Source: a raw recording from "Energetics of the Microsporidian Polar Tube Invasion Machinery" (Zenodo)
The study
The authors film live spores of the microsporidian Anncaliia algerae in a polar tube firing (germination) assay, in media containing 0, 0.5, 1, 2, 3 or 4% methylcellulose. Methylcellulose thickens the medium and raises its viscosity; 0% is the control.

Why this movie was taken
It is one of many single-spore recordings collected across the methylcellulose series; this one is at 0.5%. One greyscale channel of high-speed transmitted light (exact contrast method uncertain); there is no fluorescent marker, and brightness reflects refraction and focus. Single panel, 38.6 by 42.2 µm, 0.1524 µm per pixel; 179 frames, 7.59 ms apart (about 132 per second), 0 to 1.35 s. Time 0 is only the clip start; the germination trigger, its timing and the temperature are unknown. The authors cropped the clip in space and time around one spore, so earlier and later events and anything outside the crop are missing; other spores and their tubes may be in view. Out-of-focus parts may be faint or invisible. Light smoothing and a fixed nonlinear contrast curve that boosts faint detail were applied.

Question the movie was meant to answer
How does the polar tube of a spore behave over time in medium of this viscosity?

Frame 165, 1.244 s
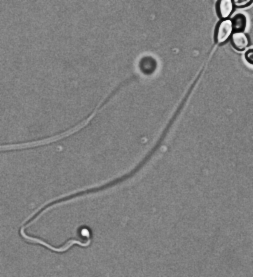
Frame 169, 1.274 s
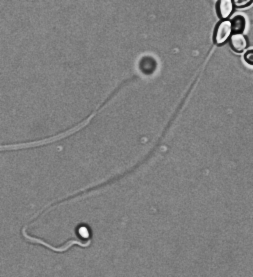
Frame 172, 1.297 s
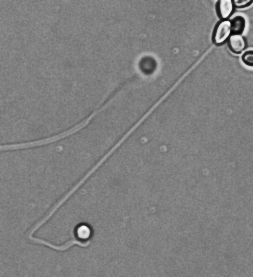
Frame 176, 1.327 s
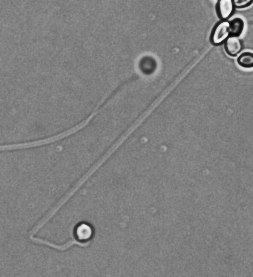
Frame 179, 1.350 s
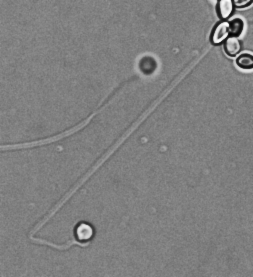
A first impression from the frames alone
The tube stays slack and curved until it has faded along its length, then shortens and snaps straight. Seen: at 1.244-1.274 s the shaft loses contrast while keeping almost its full S-shaped path. By 1.297 s it is nearly straight and the visible tube is about 4 µm shorter. The order is therefore fade, then recoil, and the two do not run together. Known: A. algerae tubes shorten rapidly after sporoplasm release (PMC10468886). Inference: dense cargo or internal pressure may hold the wall stretched. Recoil would then be triggered when the rear of the cargo leaves the shaft, so the snap would mark loss of internal support and not the start of emergence. Movement in depth contributes to the fading and to projected length, so the causal link is unproven.

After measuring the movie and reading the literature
Fired tube's tightening need not follow its fading
As a microsporidian parasite's cargo leaves its injection tube, the tube fades and tightens, but the order varies: in three of five filmed firings the shape changed before the shaft faded, and in the original movie and one other the large tightening came after fading.

What could not be tested comes first. True tube length, internal pressure and position of the cargo need depth imaging and labels. Everything here is a two-dimensional projection of cropped transmitted-light clips, so tilt could change length and refocus could change contrast. Light smoothing and a nonlinear contrast curve alter amplitudes, but not the frame in which a shape first moves.

An Anncaliia algerae spore fires a tube, cargo passes along it, and a round sporoplasm swells at the end. The first reader saw the shaft fade while curved and then snap straight, and suggested recoil is triggered when the cargo's rear leaves the shaft.

In this movie the sequence of the large move is real. Mid-shaft contrast falls to half over frames 164-169 while the S-shape persists; the shaft is straight by 171, with about 3 µm less projected shaft. The separation is not clean. Cargo appears at 163, small shape change and shortening begin at 163-164, the proximal and middle thirds dim at 165, but the distal third already dims at 163. The spore cluster starts creeping toward the tube at 164. The shaft also changes from dark to bright across the snap, so refocus probably contributes to the fade.

I applied one onset rule to five firings. Shape changed before any third faded in three of five: 0.5% spore 8 (100 against 103), 2% spore 4 (283 against 284-286) and, weakly, 0% spore 14 (167 against 170-174). For the first two, a second shape measure and the frames agree. Against this, 1% spore 9 faded first, with cargo out from 158, fading from 161 and the clear shape change about 166. The main movie is mixed: its large snap follows the fade. A sixth clip was too defocused to order.

The reader's named refuter, shortening or straightening that precedes fading, is therefore seen in some firings: completed fading is not an obligatory trigger. It remains possible for the final snap in this spore, and a gradual loss of support as the tube empties is not excluded. Elastic tension, and a hold-up followed by slip in the late-snapping spores, are inference.

Shortening after cargo release is already published for this species (PMC7526891; PMC10468886), and for V. necatrix along with narrower empty tubes (PMC10931468). The source paper, searched by keyword, does not appear to discuss it. What remains is a small timing lead from five firings, with one clear counterexample.

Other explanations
1. Reader's trigger: cargo rear leaves, support is lost, recoil follows. For: main movie's large snap and 1% spore 9 (2 of 5). Against: 3 of 5 with shape change first. As a general rule 0.1; for the final snap in this spore 0.35. A version in which gradual emptying gradually lowers support is not excluded.

2. Tilt and refocus only. For: dark-to-bright reversal across the snap; all lengths projected. Against: slack is taken up into a straight line; the spore is pulled toward the tube; shortening is published. Sole cause 0.1; contributor to the fade 0.6.

3. Flow or stage drift. Against: neighbouring tube and debris still. 0.03.

4. Splice or dropped frames. Against: even frame differences. Below 0.02.

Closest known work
PMC7526891 (opened by keyword), nearest: tubes shorten after cargo expulsion, 24% in E. hellem, 3% in A. algerae, 5% in E. intestinalis 3 s after ejection, segments contracting at slightly different times. Same: the shortening. Differs: no frame-by-frame order against emergence and contrast.

PMC10468886 (opened by keyword): review; rapid shortening once sporoplasm is released. Same phenomenon, no timing.

PMC10931468 (opened by keyword): V. necatrix; tube shortens after cargo emergence; filled tubes wide and thin-walled, empty ones narrow and thick-walled. Same: link of emptying, narrowing and shortening. Differs: species; diameters from static snapshots.

PMC10381864 (opened by keyword): PTP1 tensile strength and elasticity; nothing on recoil. PMC10865828 (opened by keyword): no match. Frixione et al. 1992, not read.

Left as new: only the variable order of tightening and fading at 7.6 ms resolution.

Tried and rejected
- First trace used different start points before and after the snap, exaggerating shaft loss; redone.
- Frame 170 automatic path jumped to the neighbouring tube; those lengths discarded.
- Whole-path tracing of other movies failed on faint late frames; not used.
- Corridor tracing jumped to the sporoplasm in the main movie from 168; not used there. Output for 0.5% spore 3 was cut off; judged by eye.
- Threshold sporoplasm area included the hook; not used as volume.
- Fixed-rule onsets: in the 1% spore the cargo-window baseline was already high, so its rule onset (164) is late, and the ±9 px corridor loses the tube after about 166. In the main movie the corridor loses the tube from 170. Cargo onset in 0.5% spore 8 is late-biased because the sporoplasm is out of focus; shape leading by one frame there is not meaningful.

